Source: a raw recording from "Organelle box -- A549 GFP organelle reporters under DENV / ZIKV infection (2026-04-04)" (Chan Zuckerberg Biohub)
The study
Live A549 human lung adenocarcinoma cells, each well carrying one GFP-tagged organelle marker, were imaged in 3D every 6 h on a spinning-disk confocal, either uninfected or infected with Dengue or Zika virus. For this marker there is one well per condition.

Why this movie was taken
It is one of nine fields from the Zika well (A6), part of a collection comparing organelle reporters across the three conditions; it was not chosen for what it shows. Left panel: GFP-tagged PNPLA2, a marker for lipid droplets, as the archive's maximum projection, which may not span the cells' whole depth; reduced in size, gamma 0.7, fixed contrast, brightest parts can saturate. Right panel: label-free phase of the same field, one plane. Scale 0.352 µm per pixel. Five frames, at 0, 6, 12, 18 and 24 h after the first; filming began a few hours after virus was added, exact delay and dose not given. No channel reports which cells are infected. Cells can move, divide or detach unseen between frames. Bleaching, drift and focus are uncorrected. Fields of one well may overlap and are not independent replicates.

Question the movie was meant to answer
Do the PNPLA2-GFP signal and the cells' appearance in phase change over 24 h in a Zika-infected well, and if so, how and in which cells?

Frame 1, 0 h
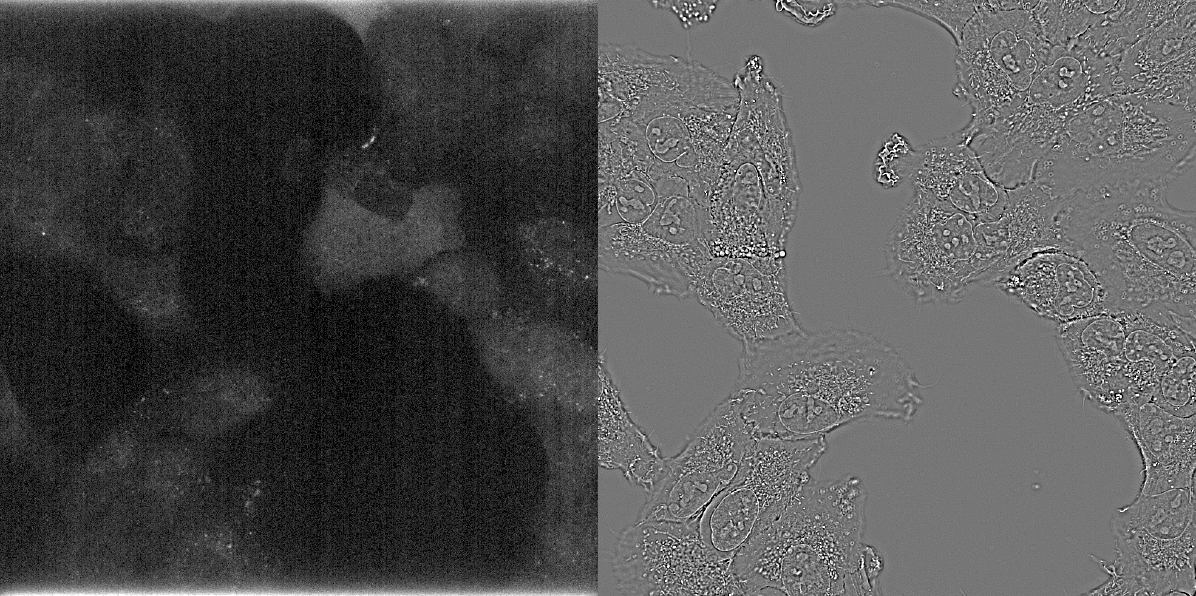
These A549 lung epithelial cells store surplus fatty acids as triglyceride in lipid droplets, which bud from the ER. PNPLA2 (ATGL) makes the first cut in triglyceride breakdown; it moves between a soluble or ER-associated pool and the droplet surface, where ABHD5 activates it and G0S2 restrains it. Its GFP signal therefore reports enzyme abundance and location, not lipid content or lipase activity. Zika replicates on remodelled ER, and other work links flaviviruses to droplets through capsid binding and lipid consumption, with droplet loss or gain depending on the system. The experiment asks whether the lipase's distribution and cell health shift over 24 h.

At this early stage most PNPLA2 appears diffuse and weak, with small puncta in a subset of cells, probably lipase-coated droplets. Expression varies between neighbours: one cell, possibly with an adjoining partner, is clearly brighter yet almost free of puncta, so high reporter level does not by itself mean droplet recruitment. The dark gap beside it coincides roughly with a neighbour's nucleus in phase. Most cells are spread in islands, with intact nuclei, clear nucleoli and granular cytoplasm; a few shrunken, vesicular bodies look dying or dead. That sparse loss is not specific to virus, and nothing here identifies infected cells.

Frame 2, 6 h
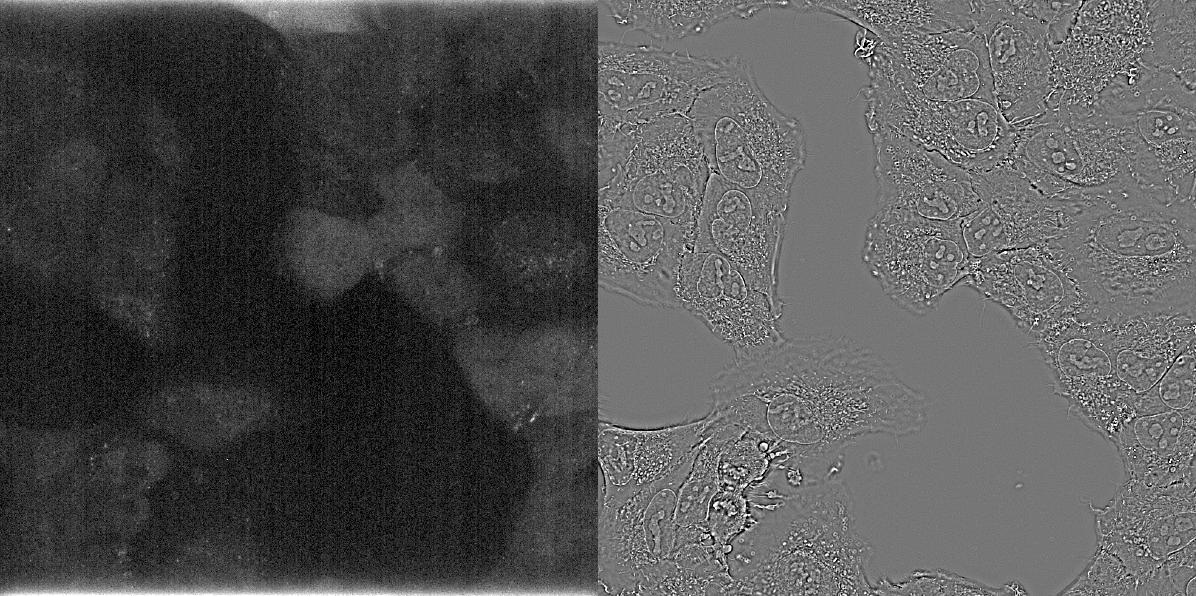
The PNPLA2 pool shows no field-wide shift onto droplets. The bright patch now resolves into two neighbouring lobes that match two nucleated cells in phase, supporting the earlier suggestion of a partner; both remain nearly puncta-free and as bright as before. A cell on the far side of the same island keeps its cluster of puncta beside the nucleus, so local droplet association probably persists there, although six-hour sampling cannot follow single droplets. Detectable puncta fall from about 52 to 37 across the field. Uninfected fields lose puncta over the same interval too, so the fall needs no viral explanation. Against that trend, a new short streak of bright puncta lies among refractile granules in a cell at the margin of the larger gap, probably droplets or degradative vesicles.

The epithelial cells remain motile: the right-hand island has spread into the gap, and a compact, dark-edged cell on its border appears to have flattened, arguing against it having been dying. In the lower-left island, though, a few cells now look contracted and vesicular with retracted borders, probably stressed or dying. Zika injury is possible, but so is ordinary culture loss, and most neighbours retain intact nuclei.

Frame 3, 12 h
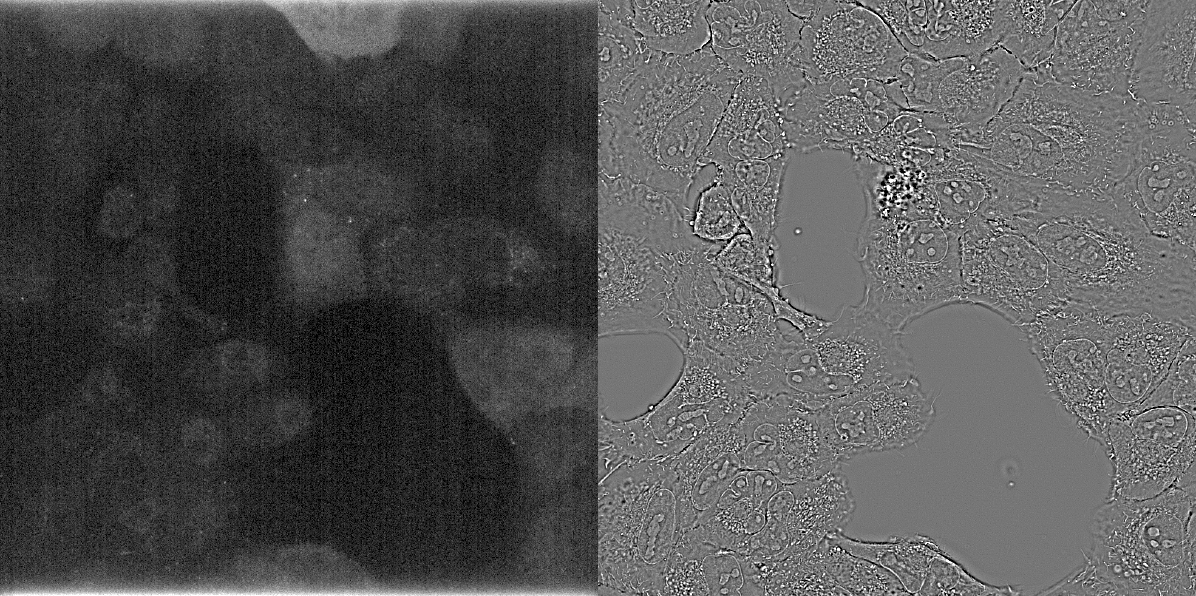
The epithelial cells are closing the open ground: the two islands have met, leaving separate cell-free pockets, and the lower-left area is now packed with nucleated cells. Migration probably does most of this, with unseen divisions possibly adding cells. The contracted, vesicular cells there are no longer recognisable; they may have detached or recovered. Fresh damage appears beside the upper pocket, where one body has broken into dark vesicles, probably a dying cell or its remains, and a cell on the opposite margin is rounded. Such scattered loss still cannot be assigned to Zika.

PNPLA2 stays mostly diffuse. In the former bright pair, one cell remains clearly bright and largely puncta-free, while the second is no longer distinct. The few sharp puncta above it lie near the vesicular body, so they could be lipase-coated droplets or autofluorescent debris. The far-side cell probably keeps its juxtanuclear cluster. Brighter cells at the top and bottom edges look diffuse too, again separating reporter abundance from droplet recruitment.

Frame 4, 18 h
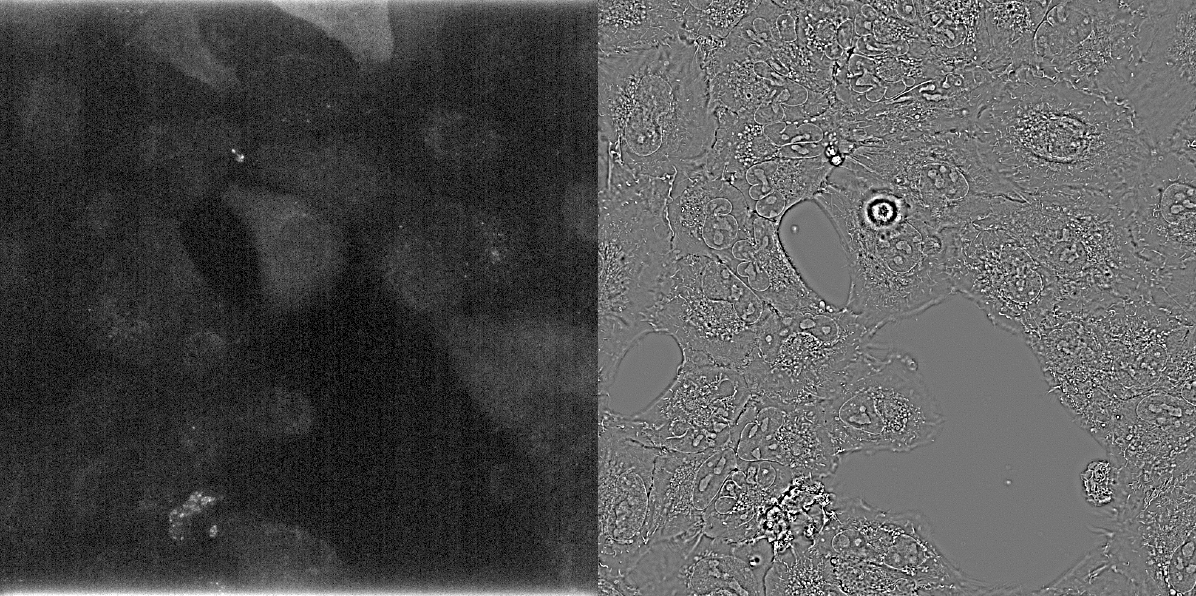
The brightest PNPLA2-GFP puncta now mark cell breakdown rather than a general move of the lipase onto droplets. A dense cluster in the lower-left island coincides with a vesicular, dark-edged body where nucleated cells lay at 12 h, and a small bright speck above the upper pocket matches compact dark bodies in phase. Either a local cell disintegrated or debris drifted in. The signal could be lipase on crowded droplets, GFP trapped in collapsing compartments, or autofluorescence. The vesicular body seen at 12 h and its puncta are gone, making debris likelier for those puncta. In its place, a round, strongly refractile body roughly 10 µm across sits over the bright cell, about 13 µm away and without bright GFP. It may be the same remains, rounded up, or another dead cell that has settled there.

Survivors keep migrating: the upper pocket has shrunk from about 1,000 to 280 µm², with the bright, diffuse cell extending along it, while the larger gap has barely closed. The cell rounded by the upper pocket at 12 h has probably respread, so rounding was not necessarily death. A new compact, granular cell borders the larger gap without matching bright GFP. The far-side juxtanuclear cluster probably persists, though weaker. Death remains scattered and not attributable to Zika.

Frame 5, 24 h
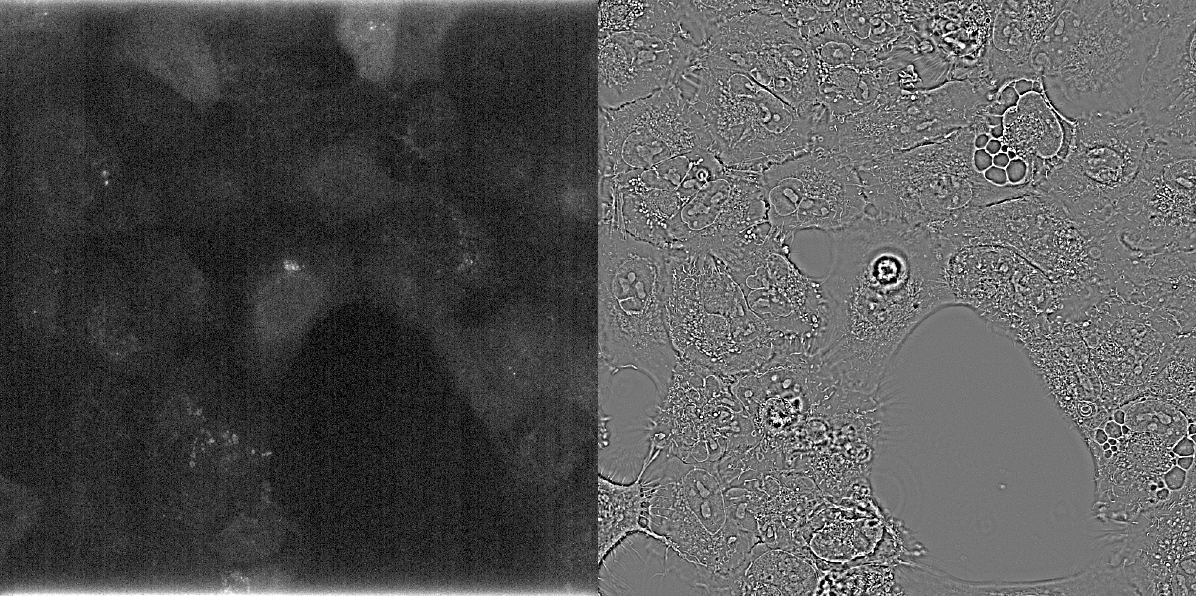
Two cells now contain large, clear vacuoles, up to about 7 µm across: one in the upper island, with vacuoles pressed around its nucleus, and one beside the larger gap, with vacuoles on both sides of its nucleus. Spread, nucleated cells without such vacuoles lay at both places at 18 h, so the swelling probably arose within six hours. In other work, Zika causes extensive ER-derived vacuolation and paraptosis-like death (PMC6971992). Two other fields of this Zika well also show vacuolated cells at this time and three uninfected fields show none, so this is the movie's strongest infection-like change. Swollen endosomes or macropinosomes could look similar, and nothing here shows these cells are infected. PNPLA2 forms no bright rims around the vacuoles, giving no support to giant lipase-coated droplets.

The compact punctate mass at 18 h is gone; scattered puncta, some ring-like, now lie higher in that island among vesicular material. They may be dispersed or engulfed debris, or lipase-coated droplets in stressed cells. The bright cell gains a cluster on its refractile body, which has shifted about 20 µm with the cell since 18 h and so is probably attached or engulfed. Puncta at the top and bottom edges also match granular, dark cells.

Elsewhere PNPLA2 stays diffuse, and the far-side puncta persist in a longer string. Migration nearly closes the upper pocket, but the larger gap stays near 4,500 µm², and cells at the lower-left edge retract.

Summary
A549 cells store fatty acids as triglyceride in lipid droplets. PNPLA2 begins its breakdown, exchanging between a diffuse, partly ER-associated pool and droplet surfaces. At 0 h the reporter is mostly diffuse, with small puncta in some cells and a bright but nearly puncta-free patch, which resolves into two cells at 6 h. Spreading cells join the islands by 12 h and nearly close the upper pocket by 24 h, while a larger gap stays near 4,500 µm² from 18 h. Damage is scattered: contracted, vesicular cells at 6 h, a vesicular body by the upper pocket at 12 h, and at 18 h a GFP-bright, punctate mass in the lower-left island and a refractile body over the bright cell. By 24 h the mass is gone, puncta lie higher in the island, and two cells elsewhere have acquired large, clear vacuoles. One cell region probably keeps its juxtanuclear puncta throughout. Most survivors stay spread and nucleated, with diffuse PNPLA2.

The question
Partly. PNPLA2-GFP shows no sustained, field-wide move onto droplets: detectable puncta fall from about 52 to 23 by 12 h and return only to 38, and mean cell signal ends within a few per cent of its start. Three uninfected fields brightened by roughly 10 to 25% meanwhile, and two other Zika fields dimmed by roughly 10 to 15%; with one well each, this is only a hint. The clearest local changes are the punctate mass at 18 h and the clusters at 24 h, several of which match vesicular or refractile material, so they may be debris or autofluorescence. In phase, most cells remain intact while a few break down (6, 12 and 18 h) and two become vacuolated (24 h). Vacuolated cells also appear at 24 h in two other fields of this Zika well and in none of the three uninfected fields, so vacuolation is probably linked to infection. Infected cells are unmarked and each condition is one well, so it cannot be proved or assigned to individual infected cells. Earlier scattered loss cannot be assigned to Zika.

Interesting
The vacuoles became evident between 18 and 24 h in two separated cells, without bright PNPLA2 rims. Their late appearance fits A549 cultures in which Zika injury becomes measurable about 24 h after infection (PMC9431523). They could be swollen ER, as in paraptosis-like death (PMC6971992), or enlarged endosomes. I am confident of the vacuoles and fairly confident of the link to the Zika well, not of their origin. Viral envelope or NS3 staining with ER, LAMP1 and neutral-lipid markers, in replicate mock and infected wells, would test this.

The bright cell's refractile body lacks a bright GFP cluster at 18 h but has one at 24 h. Body and cell moved about 20 µm together, so the body is probably attached or engulfed rather than loose. The cell may be digesting a corpse or recruiting lipase to a compartment; autofluorescence or a focus change are alternatives. Confidence in the cause is low. Frequent 3D imaging with membrane and lysosome dyes and an untagged control would distinguish them.

Diffuse brightness and puncta are uncoupled between cells: the brightest cell long lacks puncta, while a dimmer one keeps a cluster. Droplet supply or ABHD5/G0S2 balance may limit recruitment. The pattern is fairly certain, the cause speculative. Oleate loading, a neutral-lipid dye and ABHD5 or G0S2 knockdown would test it.

